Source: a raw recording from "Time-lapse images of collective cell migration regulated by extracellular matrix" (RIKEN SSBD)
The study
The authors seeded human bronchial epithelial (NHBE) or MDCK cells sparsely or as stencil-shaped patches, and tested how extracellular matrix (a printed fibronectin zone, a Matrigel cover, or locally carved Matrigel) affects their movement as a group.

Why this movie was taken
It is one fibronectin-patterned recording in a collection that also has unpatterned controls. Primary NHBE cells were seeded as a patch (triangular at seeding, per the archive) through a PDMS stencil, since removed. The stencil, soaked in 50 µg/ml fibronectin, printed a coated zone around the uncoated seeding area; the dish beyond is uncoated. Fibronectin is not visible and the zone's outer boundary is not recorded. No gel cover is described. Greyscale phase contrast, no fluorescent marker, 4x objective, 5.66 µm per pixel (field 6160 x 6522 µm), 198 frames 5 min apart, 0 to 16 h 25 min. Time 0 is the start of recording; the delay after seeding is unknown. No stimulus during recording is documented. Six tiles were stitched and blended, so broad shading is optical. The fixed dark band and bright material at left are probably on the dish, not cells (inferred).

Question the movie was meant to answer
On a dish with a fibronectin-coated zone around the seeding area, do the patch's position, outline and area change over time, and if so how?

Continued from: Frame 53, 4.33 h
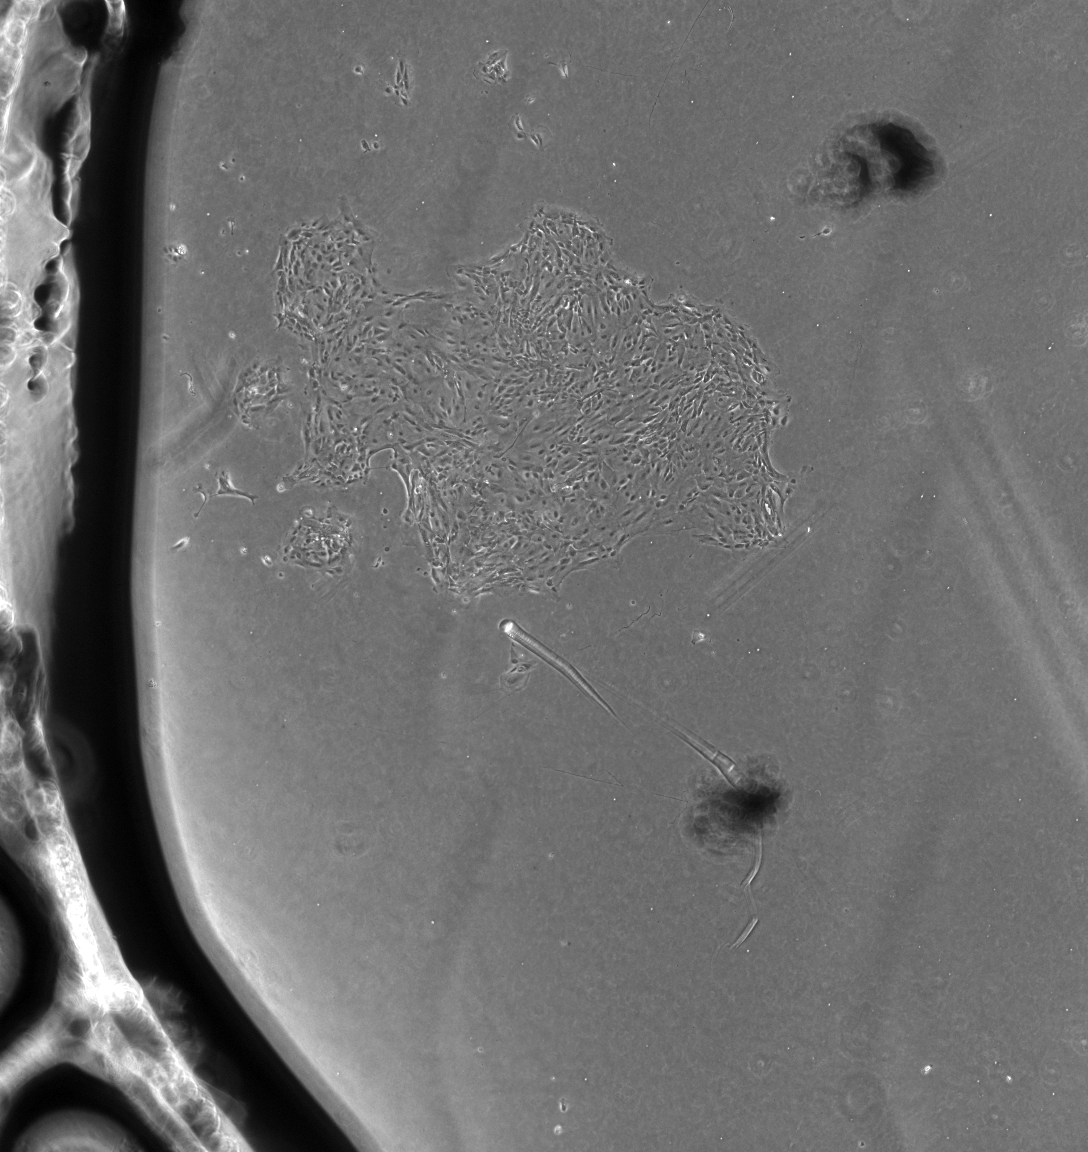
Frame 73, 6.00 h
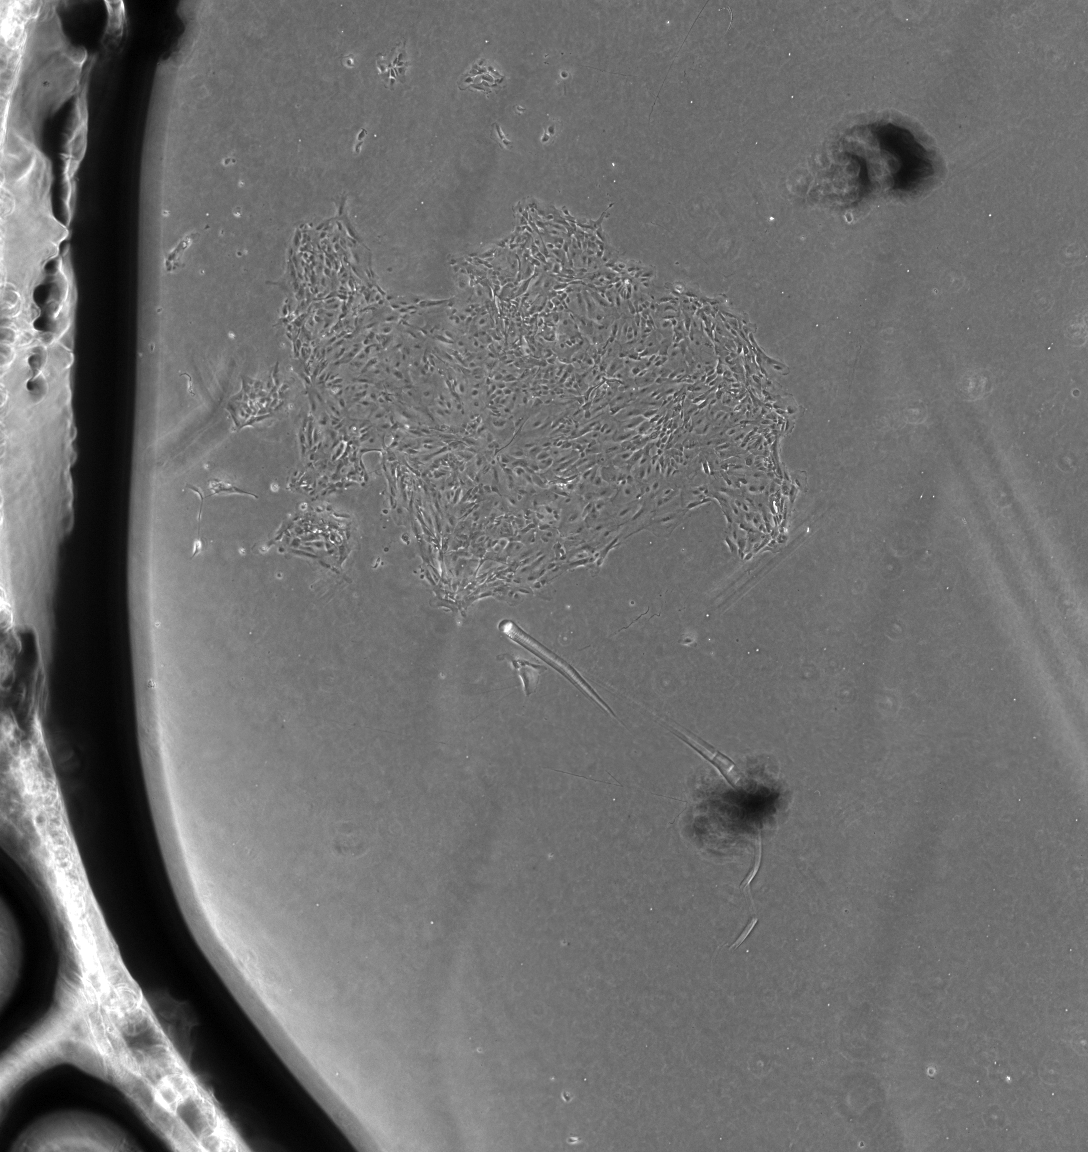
The patch now begins to gain ground while it redistributes its cells, filling some hollows and opening others. Its area, nearly steady until about 4.5 h, rises by some 3% over this interval, with its position little changed. The corner lobe's outer flank continues moving inward, but its base broadens as the indentation below it fills. Cells also close most of the cell-free gap under the bridge, so the lobe and sheet become one continuous margin there, and the old smooth bay narrows almost to a slit. Crawling from the sides or contraction around the margin could each do this, and probably both contribute.

The lower tip meanwhile reaches roughly 70 to 100 µm farther and sharpens, as if a few strongly gripping cells draw followers along. On the opposite flank, the new bay between the horns becomes shallower, while a deeper concavity opens behind the lower horn, leaving it more drawn out. That bay was therefore not a lasting tension boundary.

The round island beside the old bay becomes more angular with little travel. The right flank and upper lobe advance while the corner lobe and lower right margin retreat. That is uneven spreading; directed migration or a fibronectin effect is still unsupported.

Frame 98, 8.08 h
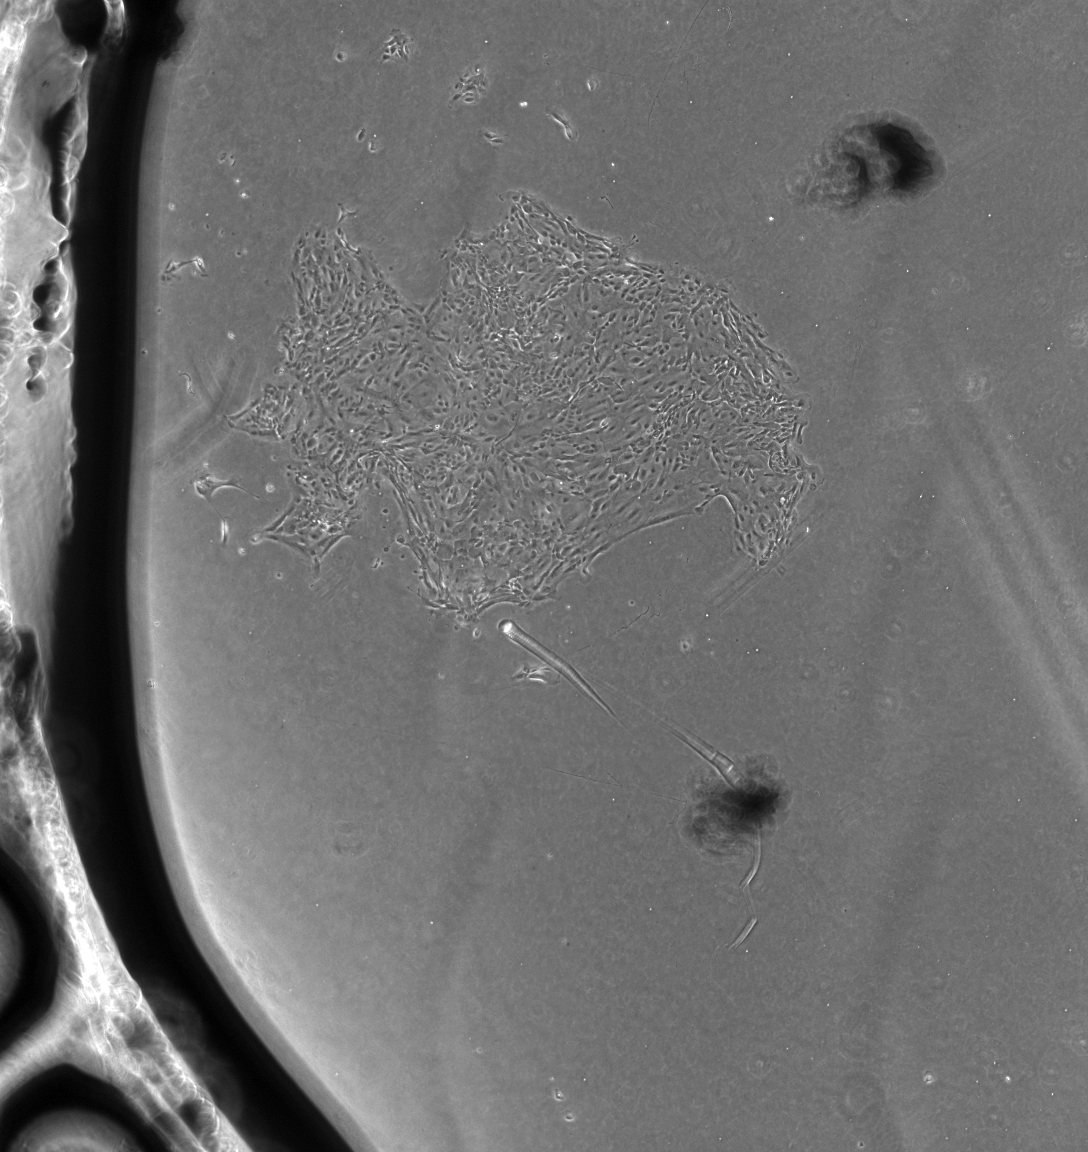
The patch now gains ground by spreading and by merging with its neighbours. The island beside its left flank closes the gap to the sheet, and the formerly round island below stretches into a star with concave sides, its upper cells now appearing to touch the sheet. Migrating epithelial cells often build cadherin junctions on contact, so these bodies are probably becoming mechanically coupled, although contact at this resolution does not prove junctions. The points suggest a few anchored cells resisting contraction between them.

The lower flank reorganises from a ragged margin into a long smooth arc with a taut strand by about 7.75 h, consistent with a shared actomyosin cable; in other epithelia concave edges tend to move by such purse-string contraction and convex edges by crawling (PMC12527913). The sharp lower tip becomes a blunt front, so its pointed, leader-like shape was temporary. The opposite flank edges outward by up to about 100 µm, while the gap beside the corner lobe narrows to a V.

Area rises by about 5% even when the islands are counted from the start, so most of this gain is spreading rather than fusion. Advances on opposing sides favour spreading over migration of the whole patch, but cannot isolate fibronectin's role.

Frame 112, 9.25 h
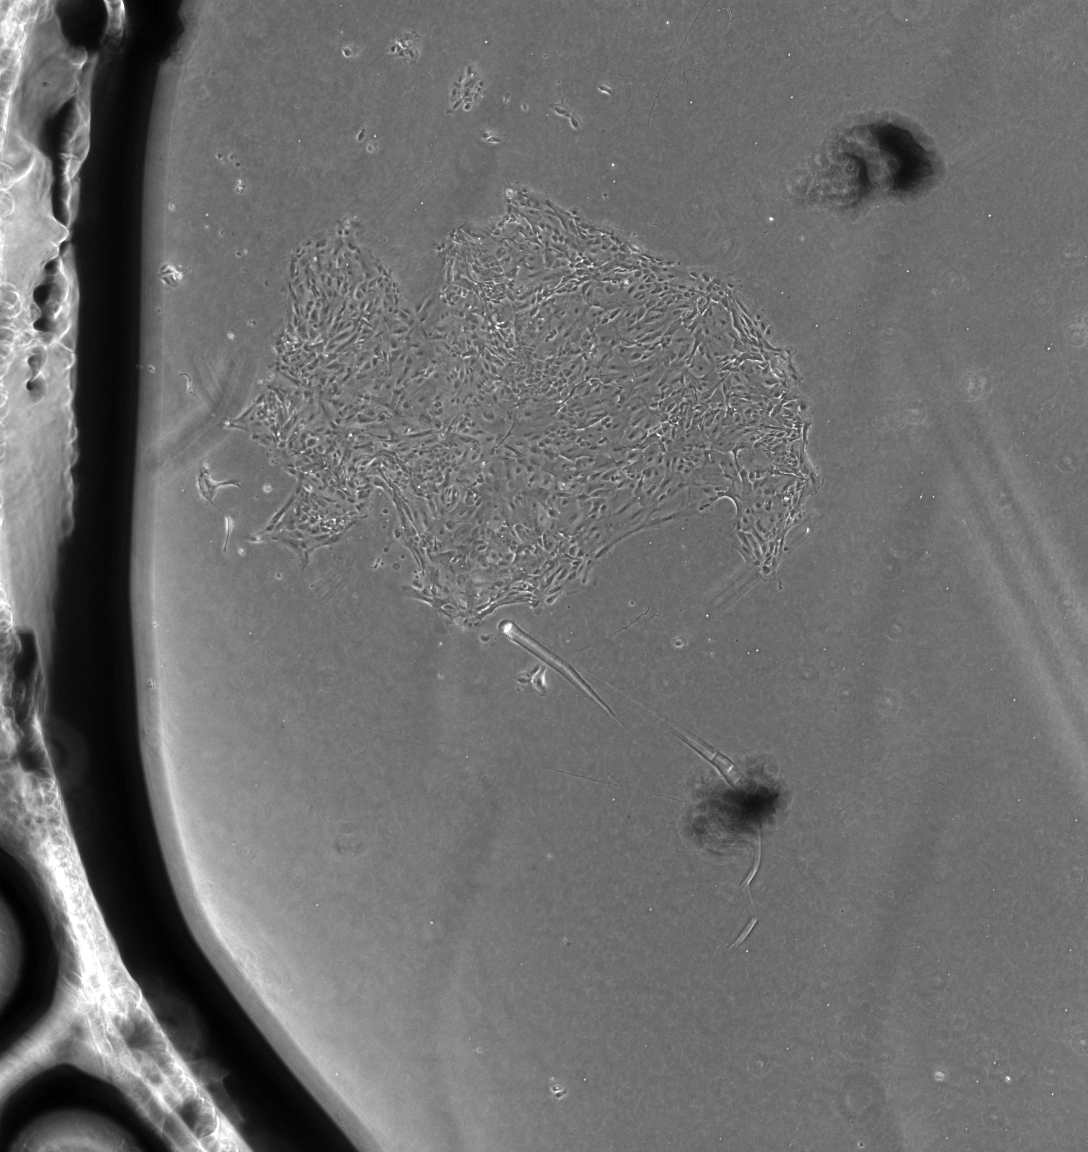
The patch consolidates its mergers while spreading on nearly every side. The former left-flank island is now a wedge continuous with the main sheet, and the star-shaped island below broadens its contact with the sheet while its downward point pulls in slightly. Probably the joined cells share load across new cadherin junctions, so weakly held points retract toward the larger body; release of their own adhesions would look much the same.

The corner lobe loses the thin projection at its tip and becomes rounder, while its inner flank creeps toward the upper lobe and narrows the V. The long lower arc persists, but its separate taut strand becomes harder to distinguish from the elongated cells along the margin, so that strand may have been transient. The opposite flank and upper lobe each advance by roughly 20 to 40 µm, a modest step for a little over an hour but repeated around most of the outline.

Strays beside the corner lobe contract into a compact cluster, showing that loose cells still cycle between spread and retracted states. Area rises by about 5% while position hardly changes, so outward spread continues steadily, and fibronectin's role remains unresolved.

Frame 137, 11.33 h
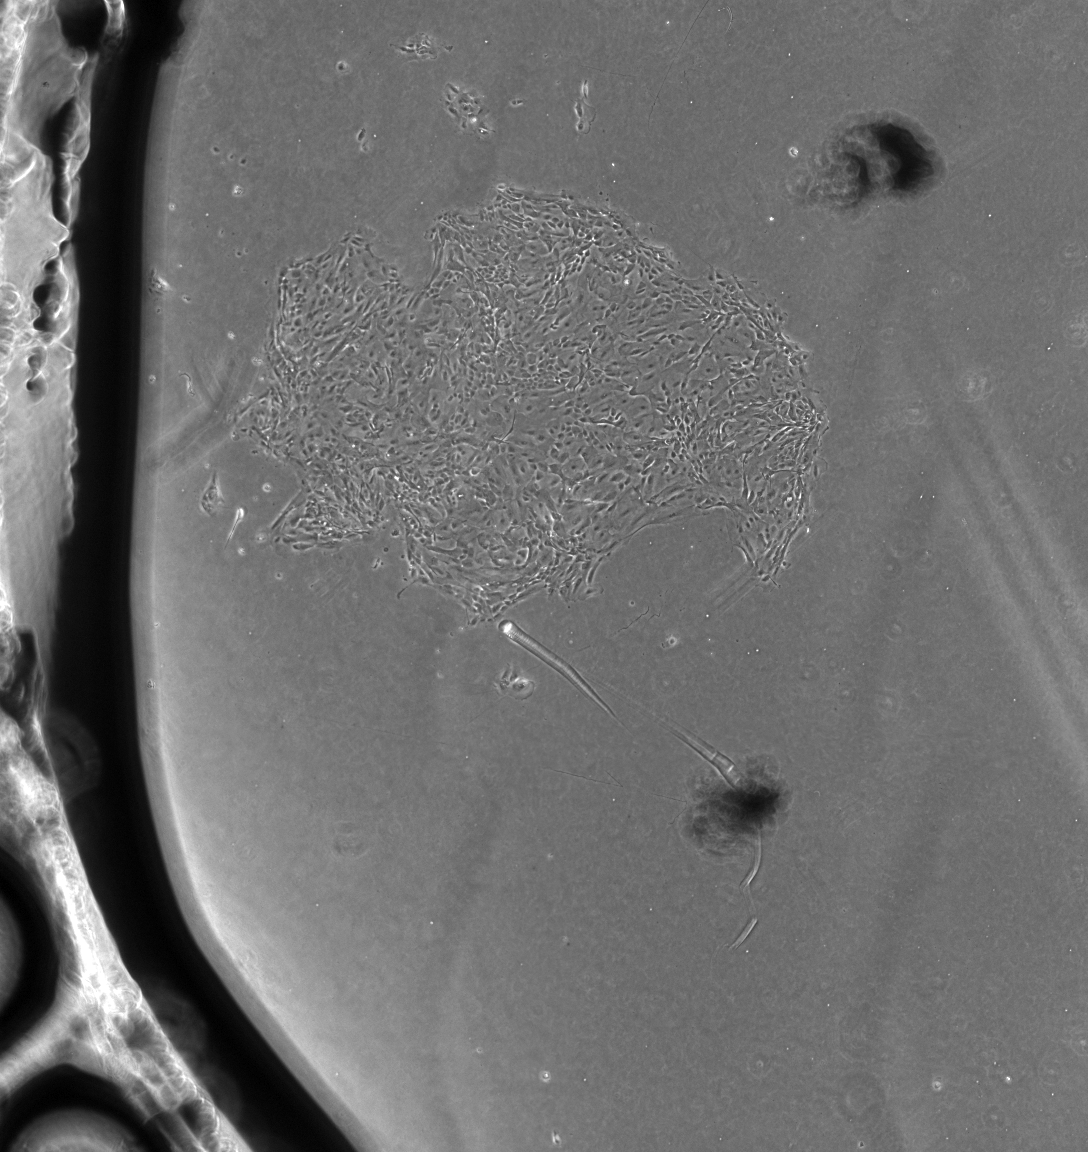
The patch keeps growing while it smooths its own outline, filling clefts, pulling in points and advancing its broad margins. The V between the corner and upper lobes fills from its base, and cells close most of the notch beside the star-shaped former island. Meanwhile the corner lobe's tip draws inward by about 70 µm, the left-flank point by perhaps 50 µm, and the star loses its long arms. Probably cells meeting across clefts build junctions and share load, while actomyosin tension reels in narrow points with few adhesions; crawling into the gaps would contribute too.

The opposite flank continues outward, by about 80 µm, and the shoulder of the upper lobe advances farther, by up to about 170 µm. The corner lobe's outer flank also moves outward, by roughly 100 µm, reversing its earlier retreat. The lower arc persists but its roof moves toward the open dish by up to 100 µm, so that edge can advance while staying taut. The group below the patch loses its prongs and shifts roughly 100 µm sideways as a compact cluster.

Area rises by about 5%. Both flanks move outward, so this is spreading more than a shift of the whole patch, and fibronectin's role is unresolved.

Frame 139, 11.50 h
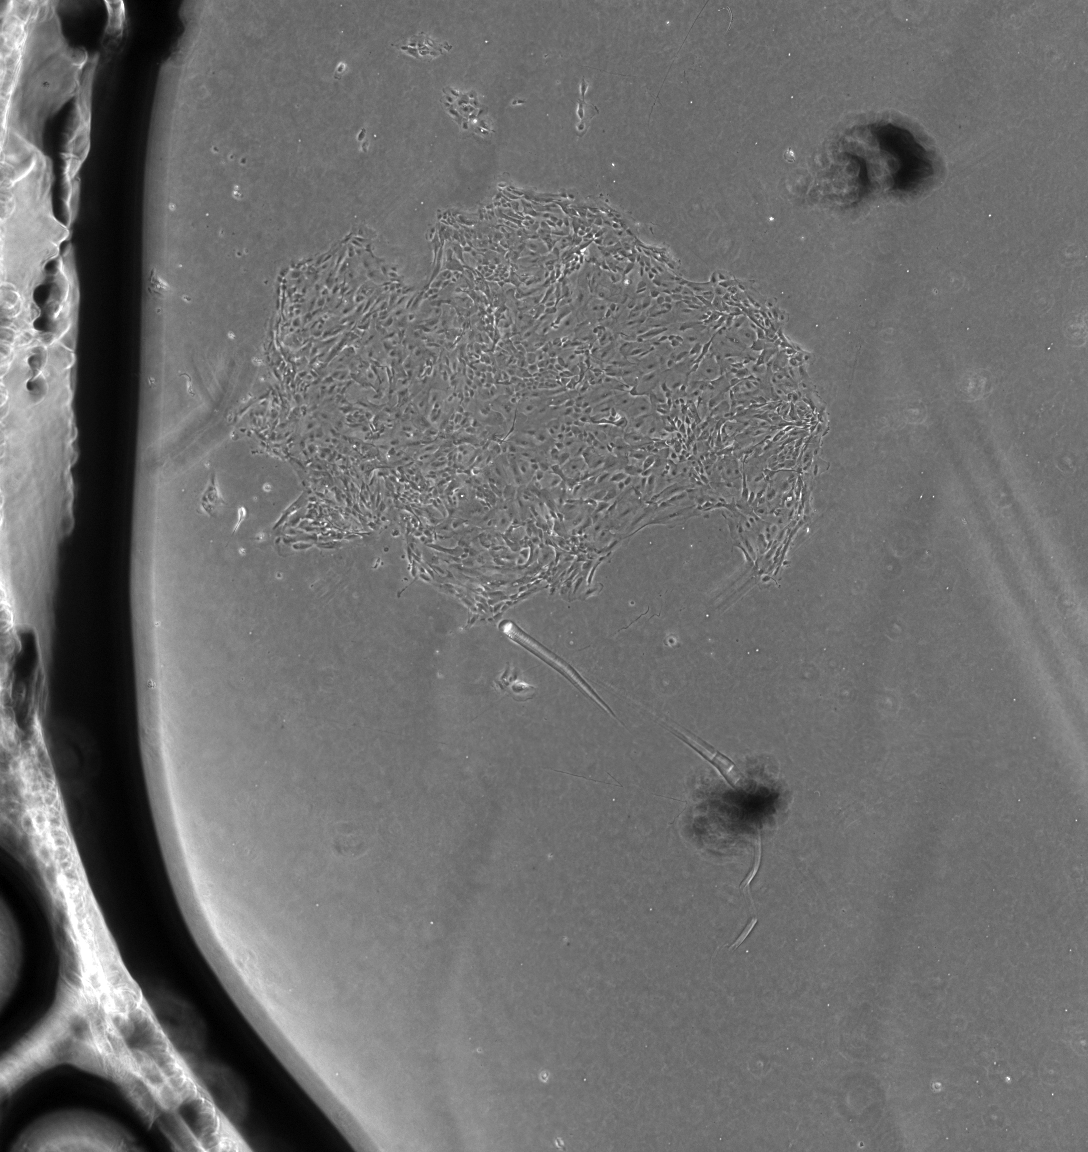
The patch holds its area, lobes and lower arc over these ten minutes, as expected when crawling cells need tens of minutes to move a margin this broad. The clearest change in the images is at the dish edge, where the dark band and bright material shift without the cells following, so it says nothing about migration.

Small, fast changes are limited to loosely tied cells. The bright, elongated stray beside the star-shaped former island shortens into a more compact body, probably by releasing its rear or tip adhesions and contracting through actomyosin; early rounding for division or detachment would look similar. The straight strand along that former island's outer side keeps its length, so the edge cells stretched there still hold their anchorage at both ends.

Over so short a time, neither net movement of the patch nor any fibronectin effect can be judged.

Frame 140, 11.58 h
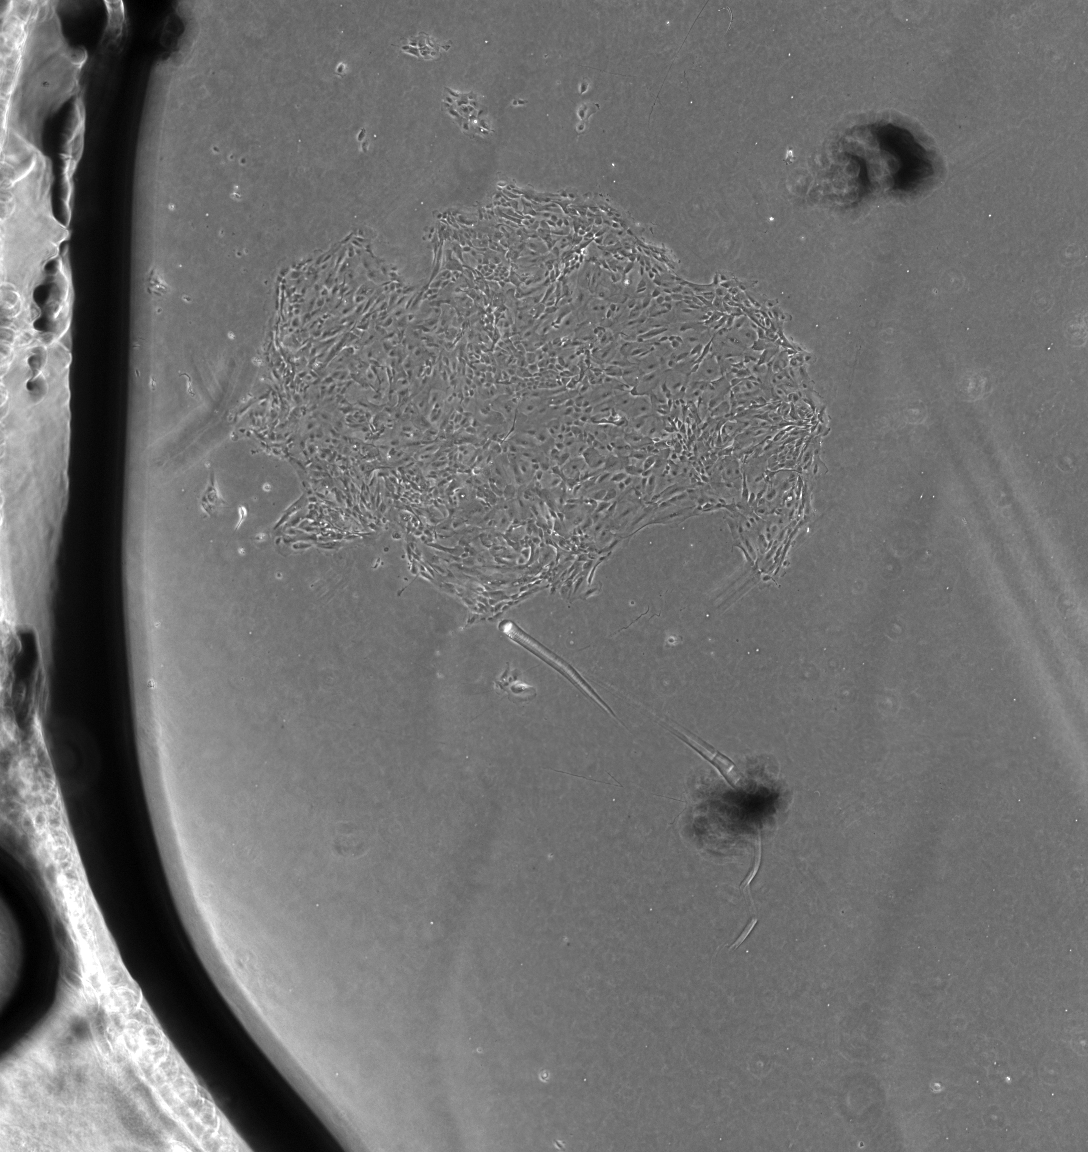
The patch does not visibly change in these five minutes. Its lobes, the wide lower arc and the notch beside the star-shaped former island all hold their places, and a thin process reaching from the lower-left margin neither extends nor retracts. This fits a sheet whose cells are held by junctions and adhesions and whose edges gain or lose ground over hours. The large change at the dish edge is not cellular: the dark band slides away from the patch while the cells and nearby dish marks stay still.

The one likely cell event is above the patch, where the elongated pair or small group of free cells appears shorter, with a gap opening along its length. A stretched contact or process has probably released and recoiled under actomyosin tension, though a focus change could hide so thin a link. Patch migration and any fibronectin effect remain untested by this interval.

